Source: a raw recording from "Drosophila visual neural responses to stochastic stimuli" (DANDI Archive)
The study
The authors image neurons of the motion-detection circuit in the optic lobe of living Drosophila by two-photon microscopy during visual stimulation. They alter ion channel expression in single cell types, or block a type's synapses with tetanus toxin, to ask how input timing sets the speed tuning of the direction-selective T4 (light edges) and T5 (dark edges) cells.

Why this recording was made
It is one of many, collected to compare T4/T5 activity between manipulated and control flies. By its label (T4T5_GC6f_TNT) this female is a genetic control: toxin transgene, no target cell type. T4 and T5 carry GCaMP6f (brighter when calcium rises; 930 nm excitation). Left: fluorescence, fixed contrast. Right: dF/F against each pixel's 25th percentile in this clip, -48.5% (black) to +421.9% (white), dim pixels damped. The clip covers 0-59.69 s, the start of a longer recording: 195 frames, each averaging 4 raw frames, about 0.31 s apart (assuming 13 Hz; the series header says 3 Hz), so faster events are blurred. Smoothed by 1 px; apparently already motion-corrected, so black margins and jumps are possible; bleaching uncorrected. Stripes or uniform flicker are probably stray stimulus light. Stimulus and its timing, scale and orientation are not recorded; no structures are labelled. Not chosen for content; may be uneventful.
Question for the movie: does T4/T5 fluorescence change during this minute, and if so where, when and for how long?

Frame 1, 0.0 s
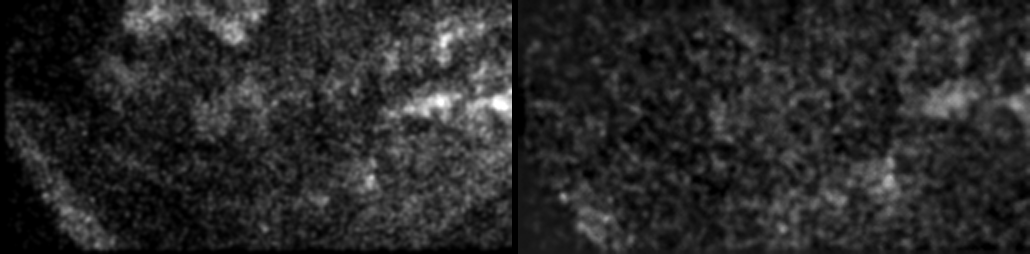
T4 and T5 neurons are the fly's first direction-selective cells. T4 dendrites in the innermost medulla layer compare differently timed inputs that report brightening, and T5 dendrites in the lobula do the same for darkening. Both send axons to the four lobula plate layers, one per preferred direction [PMC5582866]. Depolarization by motion in that direction opens voltage-gated calcium channels, and GCaMP6f reports the calcium rise. In the wider study, altering or silencing input neurons tests how input timing sets speed tuning. This control fly carries the toxin transgene without a target cell type, so its inputs should be intact and its responses give the baseline.

At the start, most of the labelled tissue is near its resting calcium level, with dF/F mostly low and grainy. The brightest fluorescence lies in streaks at one side of the field and in patches along its upper edge, probably neurite bundles or terminals, though nothing identifies the layers. Brightness alone reflects indicator amount and focus as well as calcium. A stretch of the brightest streak is about twice its baseline and a small spot below it, in the close-up, is higher still, while part of the oblique band at the opposite edge is mildly raised. That could be early activity, unbleached indicator at the start of the recording, or slight tissue movement; later frames must decide.

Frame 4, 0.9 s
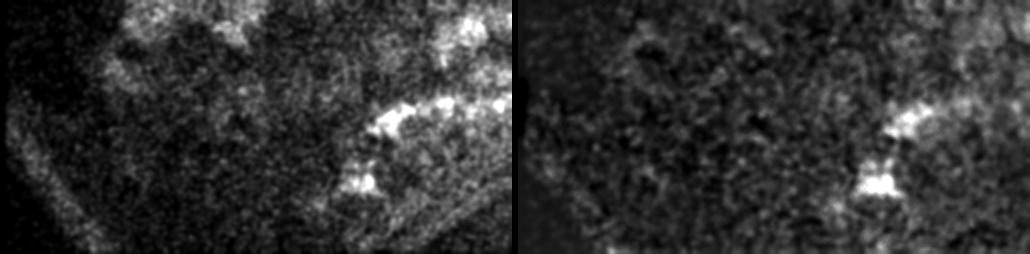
Small groups of T4/T5 processes now show calcium rises one after another, so the mild signal along the streak at the start was probably early activity, at least in part. A spot on the streak brightens by 0.3 s along with a short branch beside it. The branch fades by 0.6 s while the spot persists, and by 0.9 s the streak's inner end and a compact cluster below it flare, the cluster reaching the top of the dF/F range, several times its baseline.

Most other tissue stays low, which argues against bleaching or a field-wide artefact; slight movement or a focus shift could still reshape the streak. Rises and falls within a frame or two fit GCaMP6f following brief depolarizations. T4/T5 arbors are retinotopic, so an edge crossing neighbouring receptive fields could recruit them in turn, but the unrecorded stimulus makes that a guess, and spontaneous activity remains possible.

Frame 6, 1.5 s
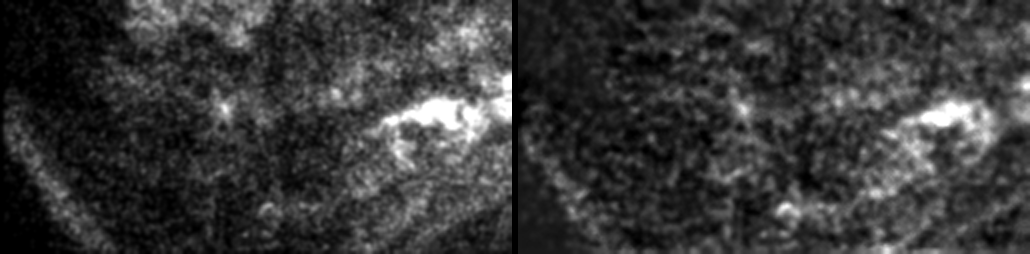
Calcium activity moves along the T4/T5 arbors, with one group falling as its neighbours rise. The compact cluster, at the top of the dF/F range at 0.9 s, dims by 1.2 s while a chain of active processes briefly bridges it to the streak. By 1.5 s the cluster has lost more than half of its peak rise, and the strongest signal has shifted outward from the streak's inner end to a broad stretch with weaker branches beneath it.

A fall of that size in about 0.6 s fits GCaMP6f clearing after a short depolarization. Voltage spreads through one small neuron within milliseconds, so this slower handover more likely reflects successive neurons. That fits a stimulus crossing retinotopic receptive fields, though separate spontaneous events would also do.

A patchy band above the streak rises mildly from 1.2 s, and small spots elsewhere brighten by 1.5 s. The opposite edge band gains about half of its total fluorescence for a moment at 1.2 s without moving sideways, so it is probably a brief calcium rise there, although a shift in depth is not excluded.

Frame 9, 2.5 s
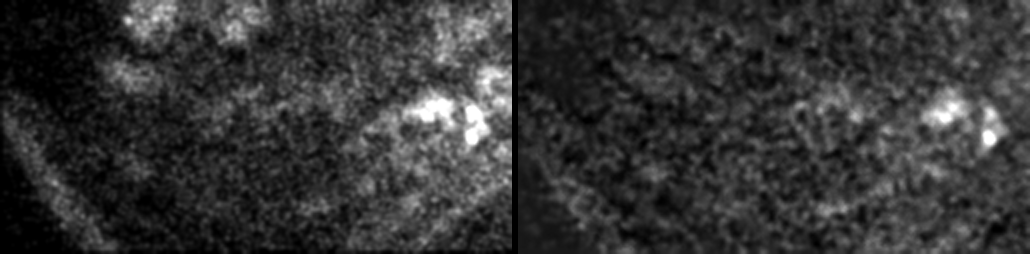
T4/T5 activity narrows to two neighbouring sites, which suggests that most of the recruited processes have stopped receiving strong drive while a few remain active. The broad active stretch of the streak shrinks by 1.8 s to a compact core, just as a pair of spots further outward flares. The core then weakens but is still well above baseline at 2.5 s. That outlasts the earlier cluster's fall, so these neurites were probably driven longer or repeatedly, rather than just clearing calcium from one brief event.

The outer pair dims sharply at 2.2 s, then its lower spot brightens again by 2.5 s. A second depolarization would explain this, but so would a small focus shift: a patch near the upper edge also becomes clearer in the raw fluorescence by 2.5 s with little dF/F change. Separately, a short row of processes below and inward of the streak peaks at 1.8 s and has largely faded by 2.5 s. Activity is no longer advancing steadily outward, so a single sweeping edge is less well supported.

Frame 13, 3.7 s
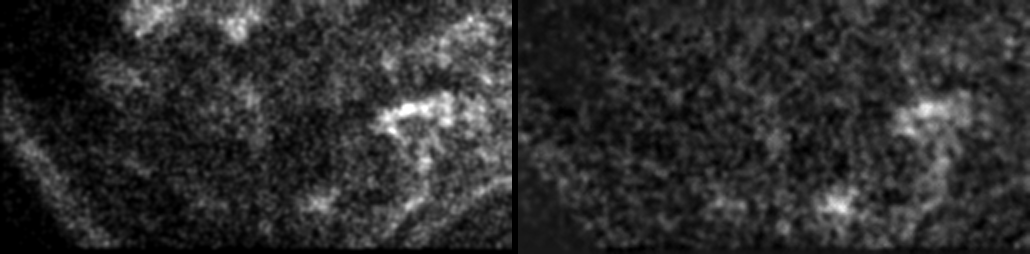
T4/T5 activity disperses again, with brief calcium rises at scattered sites around a longer-lived core on the streak. The core halves at 3.1 s, recovers by 3.4 s and extends toward the streak's inner end by 3.7 s, which favours repeated drive over slow clearance from a single event. The outer pair is still strongly active at 3.1 s, declines through 3.4 s and is low by 3.7 s.

Other processes flare for only a frame or two: inward of and below the streak at 2.8 s, mid-field at 3.1 s, and a short segment under the core at 3.4 s. By 3.7 s a compact cluster lights up at the outer end of the row that peaked at 1.8 s, possibly neighbouring neurites of the same group. The order follows no single direction, so patchy stimulation or spontaneous firing now seems likelier than one sweeping edge. The streak's new hooked outline may partly reflect movement, since the nearby tissue also changes shape.

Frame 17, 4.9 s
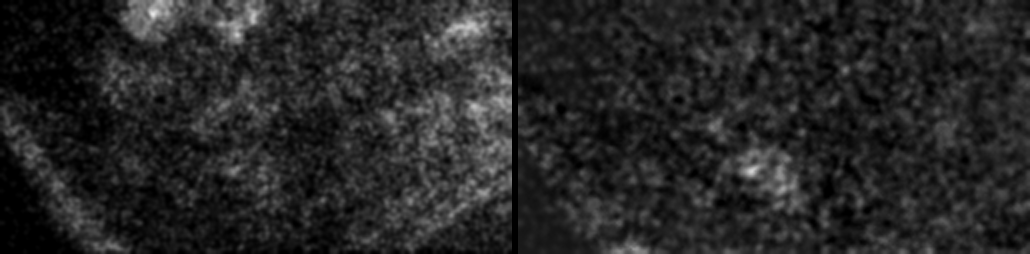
The long-lived activity on the streak ends, and calcium then rises in a different group of T4/T5 processes nearer mid-field. The core has already lost half of its dF/F at 4.0 s, when the compact cluster below is still strong and the patchy band above the streak rises mildly. The cluster drops by 4.3 s, and by 4.9 s both are near background. The end of synaptic drive, followed by calcium clearance, would produce such a staggered fall.

The streak and the fine lines below it sink into haze over the same frames. The upper-edge patches keep their outline and position, so a general loss of focus is unlikely; the haze is more simply what this tissue looks like when few of its neurites are active. A local shift in depth remains possible.

The mid-field processes are faintly raised at 4.6 s and peak at 4.9 s, inward of the fading cluster, probably as newly driven neurons. A patch in the outer upper corner brightens briefly around 4.3 s. A spot at the lower margin at 4.9 s could be an edge effect of movement.

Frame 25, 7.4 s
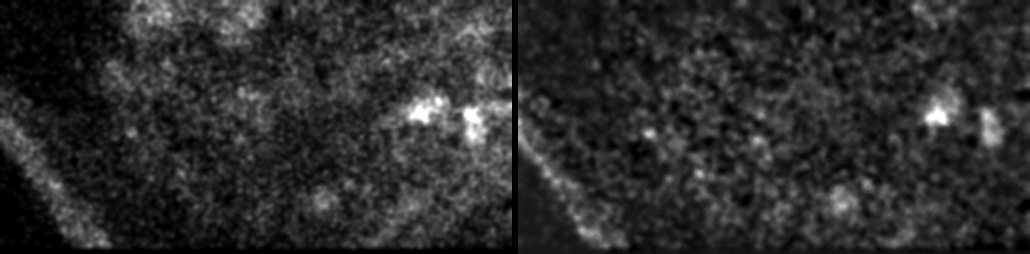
T4/T5 processes on the streak become strongly active again, so the fall at 4.9 s was a pause rather than a lasting end. The mid-field group fades by 5.5 s as a compact spot inward of and below the streak brightens; it peaks at 5.8 s, is nearly gone at 6.5 s and returns at 7.1 s, which suggests a second depolarization of the same neurites.

The streak's core recovers in steps, about double its baseline from 5.5 s, near 200% dF/F at 6.5-6.8 s and above 300% from 7.1 s. It holds at 7.4 s as a neighbour further outward strengthens. Another group low in mid-field is active from 6.5 to 7.1 s. This local, staggered rise fits calcium entry into separately driven neurons better than a whole-field shift.

The opposite edge band brightens along its outer border from 6.8 s. It is displaced slightly outward at 7.1 s, which sharpens the rise along that border, but its summed fluorescence is up by nearly half, so sideways movement alone cannot explain it. Either its processes are active too or it has moved in depth.

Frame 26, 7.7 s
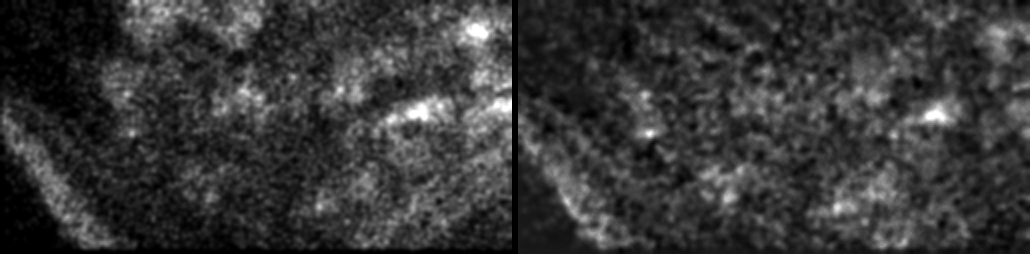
Calcium rises across much of the labelled tissue within one frame, while the T4/T5 processes on the streak keep theirs high. Mid-field, the patchy band above the streak, the area below the core and the edge band all brighten together at 7.7 s, whereas the tissue-free corner hardly changes, so stray light is not the main cause. Broad simultaneous recruitment points to a shared drive, probably visual, although a shift in depth could add to it.

The core stays near the top of the dF/F range from 7.1 to 7.7 s, so it is probably still being driven or was driven again, because one brief depolarization should have begun to clear. Its outer neighbour loses most of its dF/F in the same frame. The streak becomes a longer, slanted line and the fine lines beneath it reappear, so a slightly different set of neurites may have come into focus, and the loss need not mean that those neurons fell silent.

A small spot far inward, near the opposite band, stays raised in both frames.

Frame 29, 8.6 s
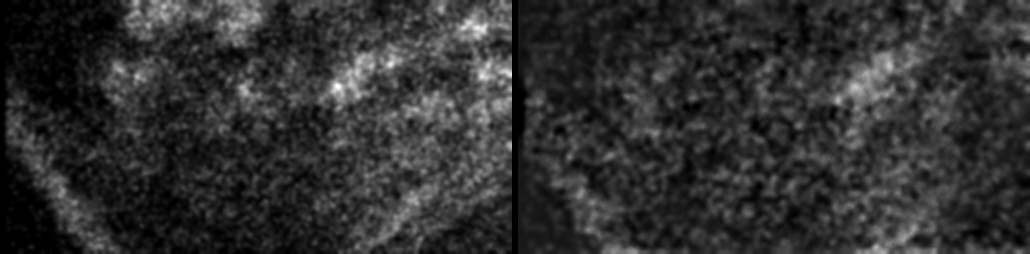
The active T4/T5 processes on the streak lose their calcium signal while a broader group in the patchy band above them becomes brighter. The core is still strong at 8.0 s, halves by 8.3 s and is down to about a quarter of its 7.4 s peak by 8.6 s. The band, already rising at 7.7 s, shows small bright spots on its lower border at 8.0 s and stays raised as a diffuse patch through 8.6 s.

Because both sites are bright together at 8.0 s, this is not simply one structure replacing another in focus. Probably separate neurons were driven, with the core's input ending as the band's continued. The streak and the fine lines beneath it sink into haze as its signal falls, as they did at 4.0-4.9 s. Sideways drift is far too small to move the signal from one site to the other; a shift in depth could still contribute.

The inward spot near the opposite band fades by 8.0 s, and the patch below the core by 8.6 s. The thin curved rise at the lower margin is probably movement.

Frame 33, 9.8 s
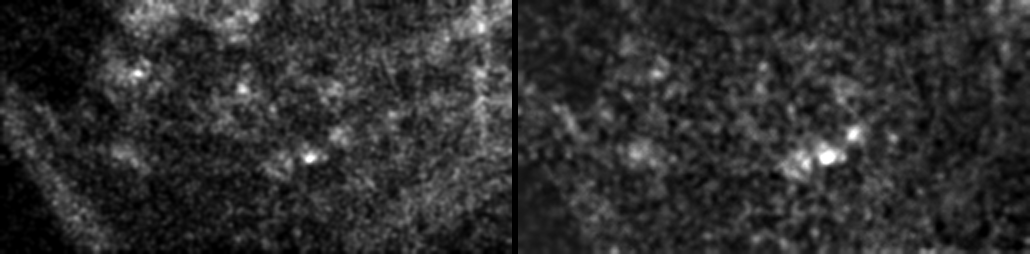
Calcium rises in T4/T5 processes at separate sites, and the strongest activity builds inward along a mid-field chain of neurites. The patchy band above the streak loses half of its diffuse rise by 8.9 s, as its raw outline breaks up, so part of that earlier signal may have been refocusing.

A compact cluster toward the opposite side, below the upper-edge patches, brightens at 8.9 s, peaks at 9.2 s and is mostly faded by 9.8 s, a time course that fits a brief depolarization. In the chain, two sites are already raised at 9.2 s. The outer spot is strongest at 9.5 s, and its inward neighbour reaches the top of the range at 9.8 s, when a third patch further inward also brightens. A compact group beside the edge band climbs steadily from 9.2 s. The staggered peaks suggest separate neurons recruited in turn, as a local moving stimulus could do. The tissue-free corner begins to brighten after 9 s, probably stray light from a brightening display, which makes visual drive likelier than spontaneous firing.

The upper-edge patches change little, which argues against a whole-field cause.

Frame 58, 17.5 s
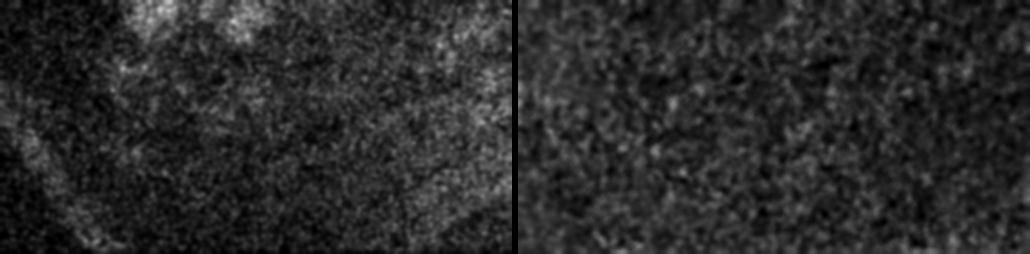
T4 and T5 neurons complete one more round of local calcium entry and then fall quiet across the field. The chain's middle site peaks at 10.2 s, and activity passes inward to its innermost patch, which peaks at 11.1 s as a ring of active processes around a dimmer centre. Two groups beside the edge band, a curved one and a compact one below it, are active together from 10.2 to 11.1 s, and a spot at the outer margin brightens later, from 10.8 to 12.0 s. The inward handover fits neighbouring retinotopic neurons recruited in turn.

By 12.3 s only a faint remnant of the ring remains, and from 13.5 to 17.5 s no clear local dF/F rise is seen. Background in the tissue-free corner climbs until about 14 s and then stays level, probably as stray stimulus light. The neurons were thus active while the display grew brighter and fell silent once it held steady, as expected of motion detectors that get little drive from a static scene. The upper-edge patches keep their outline, so loss of focus is unlikely. The bright streak has sunk into diffuse haze, so much of its early brightness was probably calcium activity rather than resting indicator.

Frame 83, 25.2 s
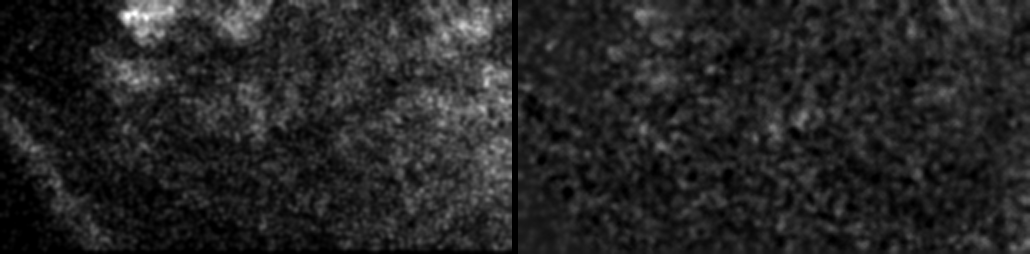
The T4/T5 neurons stay mostly quiet, with one modest local episode near the end. A crescent-shaped group just below the upper-edge patches, close to the cluster that flared at 9.2 s, rises from 22.8 s, peaks at 23.4 s at about 200% dF/F, dips, rises again at 24.3 s and is still weakly raised at 25.2 s. A fainter site below it brightens at the same moment. Two peaks suggest repeated depolarization of a few neurons.

The background in the tissue-free corner stays high until about 20.5 s and then falls through the rest of the interval, so the display was probably darkening when this group fired. T5 neurons, which respond to darkening, are a possible source, but nothing here separates T5 from T4.

Before that, the compact group beside the edge band that was active at 10-11 s shows weak rises at 18.5 and 20.0 s, with the edge band blurring over the same moments, so either faint activity or slight movement is possible. The streak does not return. The upper-edge patches brighten somewhat from 23.7 s, which could be weak activity or refocusing.

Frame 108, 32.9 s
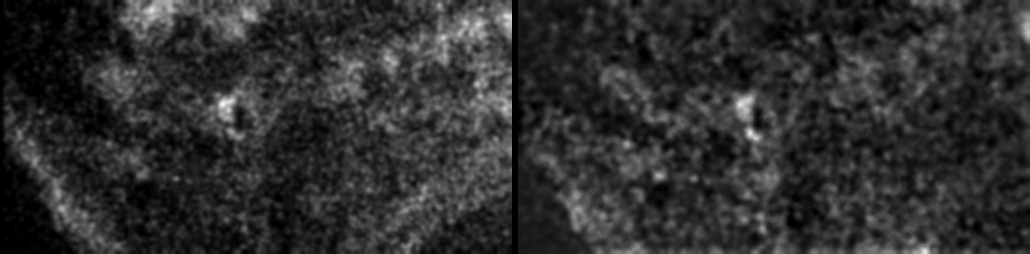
T4/T5 neurons return abruptly to calcium entry at 32.0 s, after a further quiet stretch. Weak mid-field rises fade by about 27 s, by when the background in the tissue-free corner has fallen to a low, steady level, probably a dark display. A thin line in the lower outer corner at 28.9 s is probably drifting tissue.

The first neurites to respond form a compact spot inward of and below the streak, at the site that flared at 5.8 s; it brightens at 32.0 s, peaks at 32.3 s and then fades. A mid-field group curving around a dim centre takes over at 32.6-32.9 s, with a smaller active spot beneath. It lies well away from the ring seen at 11.1 s, so these are probably different neurites. The shift from one site to the next within a few tenths of a second suggests neurons recruited in turn.

A broad rise accompanies them. Tissue fluorescence climbs by more than half and the edge band nearly doubles between 31.7 and 32.6 s, while the corner background rises only slightly and the upper-edge patches keep their outline. Stray light and general refocusing therefore explain little of it, and a shared, probably visual, drive is the likelier cause.

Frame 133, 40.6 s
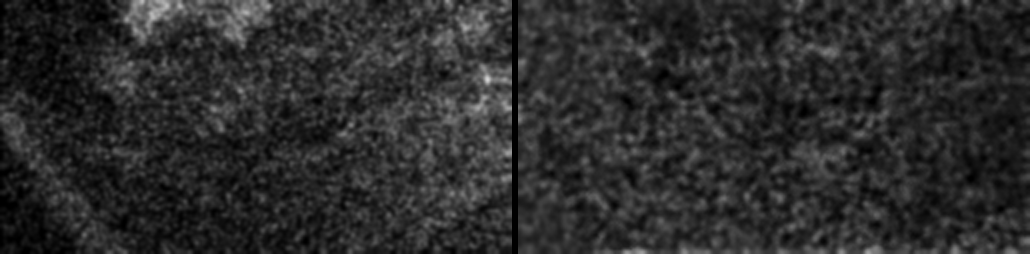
The T4/T5 response passes toward the edge band and then ends, so activity in this episode lasts about 3 s in all. The curved mid-field group is fading by 33.2 s, weak patches appear in the band above the streak at 33.2-33.5 s, and a short, slanted group below the upper-edge patches, nearer the edge band, becomes active at 34.2 s. It peaks at 34.5 s in both raw fluorescence and dF/F and is gone by 35.4 s. Separate sites peaking at successive moments fit different neurons recruited in turn by a stimulus crossing their receptive fields.

The widespread rise decays between 33 and 35 s, the edge band included, whereas background in the tissue-free corner climbs from 34 to 37 s. Stray light therefore cannot explain the widespread signal, and its decline probably reflects falling calcium.

One brief mid-field spot at 37.8 s is above noise; otherwise no strong rise is seen through 40.6 s, when the corner background is again high and steady. Bright spots at the outer margin at 34.2 and 40.6 s have little matching dF/F, so they probably reflect tissue drifting in focus.

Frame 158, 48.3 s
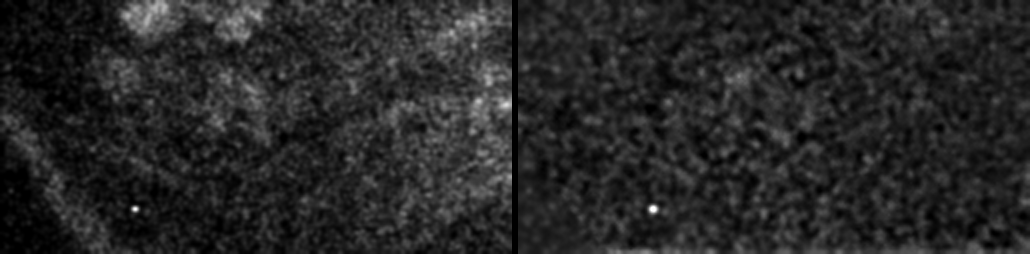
A few small groups of T4/T5 processes have modest calcium rises, and the rest of the population stays near baseline. A mid-field spot brightens from 40.9 s and peaks at 41.2 s, at the site of the chain that was active near 10 s. A compact cluster between the edge band and the upper-edge patches is raised from 41.5 to 43.1 s, peaking at 41.8 s and dipping at 42.5 s, so these neurites may have depolarized more than once. It sits where the lower group beside the edge band was active at 10-11 s, and clearly apart from the slanted group of 34.5 s. Background in the tissue-free corner is steady through these events, so nothing links them to a change in the display; spontaneous firing is possible.

That background then declines from about 45 s. Two neighbouring mid-field groups rise briefly in turn at 47.7 and 48.0 s, each to nearly 200% dF/F, as the display probably darkens. T5 neurons could produce this, but so could slight refocusing, since these patches and the upper-edge patches also become clearer.

The isolated, saturated point at 48.3 s is too small and sharp to resemble neurite clusters, so a detector event or particle is likelier than calcium.

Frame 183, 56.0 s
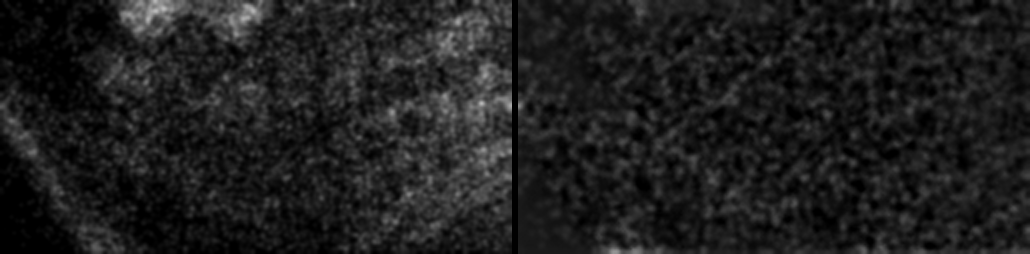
The T4/T5 population stays near baseline, with two brief, local candidates for calcium entry. A small spot in the lower outer tissue rises at 53.2 s to about 140% dF/F and is gone by 54.2 s. At 53.5 s a compact spot at the outer margin becomes the brightest structure in the field, with a moderate dF/F rise and a faint extension inward; it begins at 53.2 s, holds through 53.8 s and is back to background by 54.5 s, as expected of a short depolarization of one or a few neurons. It lies where the margin spot of 11-12 s was, which favours real activity of the same neurites, although at the margin a bright neurite sliding into view is also possible. Movement is evident at 50.8 s, when the outer tissue sharpens into bands with only a mild, patchy dF/F rise.

A tiny spot on an upper-edge patch at 49.5 s is too brief and small to interpret. The saturated point at 48.3 s was present in one frame only, consistent with a detector event or passing particle.

The corner background falls to its low level by about 51 s and stays there, and the upper-edge patches remain bright. A static, probably dark, display explains the quiet better than indicator loss.

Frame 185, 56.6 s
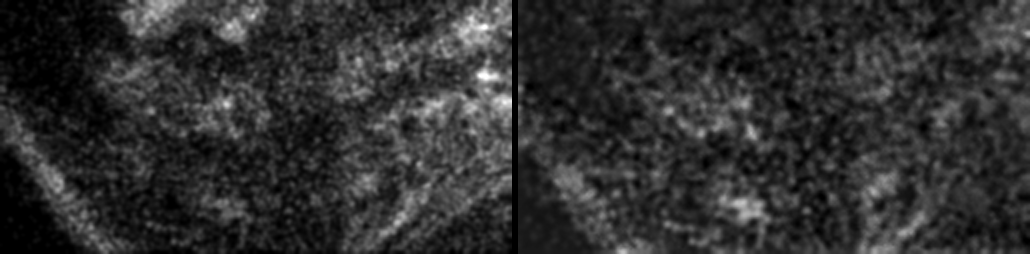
T4/T5 neurons become active across much of the field, abruptly ending the flat baseline of 56.0 s. At 56.3 s two compact groups rise in raw fluorescence and dF/F: a stronger one in the lower outer tissue, where the cluster of 0.9 s and the small spot of 53.2 s lay, and a weaker one at lower mid-field. By 56.6 s the mid-field group has risen more than fourfold while the outer one has levelled off, so separate neurons with calcium entry at slightly different times are likely.

The broader change is probably activity too. A patchy area below the upper-edge patches rises, the outer tissue brightens into slanted bands, and the edge band doubles its fluorescence without shifting sideways. Meanwhile the upper-edge patches keep their outline and the tissue-free corner barely brightens, which leaves little room for stray light or a general focus change, though a small shift in depth could sharpen the outer bands. Such sudden, widespread recruitment after a long quiet stretch points to a shared drive, most simply a renewed visual stimulus.

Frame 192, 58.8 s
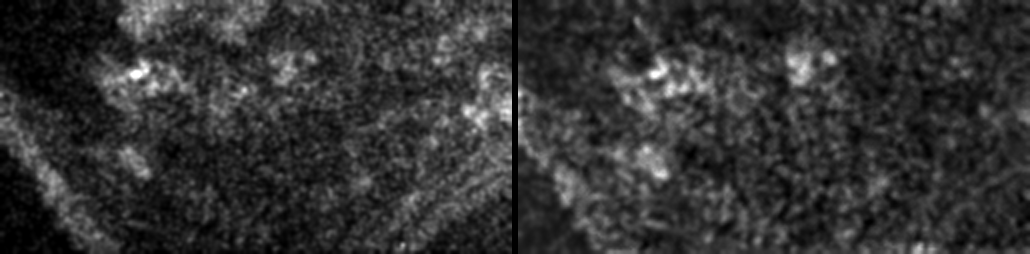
The broad T4/T5 response peaks and then concentrates into repeated, local calcium rises between mid-field and the edge band, as activity lower in the tissue dies away. The edge band reaches almost three times its resting fluorescence by 57.8 s and then declines. The lower mid-field group fades by 57.2 s, and the outer group weakens from 57.8 s. Meanwhile the patchy area below the upper-edge patches resolves into a slanted chain of active processes, strong by 57.2 s.

By 58.2 s the signal is concentrated in the chain's half nearest the edge band. It weakens at 58.5 s and flares again at 58.8 s, consistent with a second depolarization. A separate mid-field cluster, visible from 57.8 s, is strongest at 58.5-58.8 s, and another group nearer the edge band becomes clear at 58.8 s, at the site active at 10-11 s.

The edge band and outer tissue lose dF/F as these groups gain it, so refocusing alone is a poor explanation. Background in the tissue-free corner climbs steadily from about 57 s, probably a brightening display, so visual drive is now much likelier than spontaneous firing.

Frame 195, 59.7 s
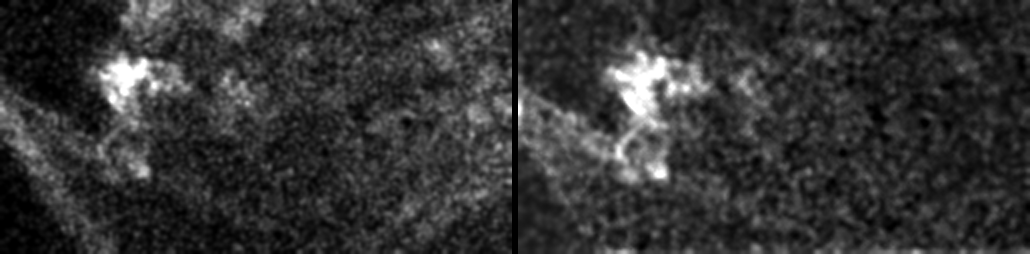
T4/T5 calcium activity shifts toward the edge band and builds into the most extensive strong event of the clip. The mid-field cluster active at 58.8 s shrinks to a small remnant by 59.1 s, just as the group between it and the slanted chain peaks. That group then fades while the chain's end nearest the edge band brightens at 59.4 s and saturates the dF/F range at 59.7 s. Peaks in neighbouring groups about 0.3-0.6 s apart fit neurons recruited in turn, perhaps by a stimulus crossing their receptive fields, although the chain was already active beforehand.

A compact spot below stays raised throughout, and by 59.7 s a thin, curved process joins its group to the flare, possibly a neurite of the same active neurons. Fine lines from the edge band may be neurites or drift, but the upper-edge patches barely change, so refocusing alone is unlikely. The tissue-free corner keeps brightening, as it did during the activity of 9-11 s, which supports visual drive. The clip ends mid-rise, leaving the duration unknown.

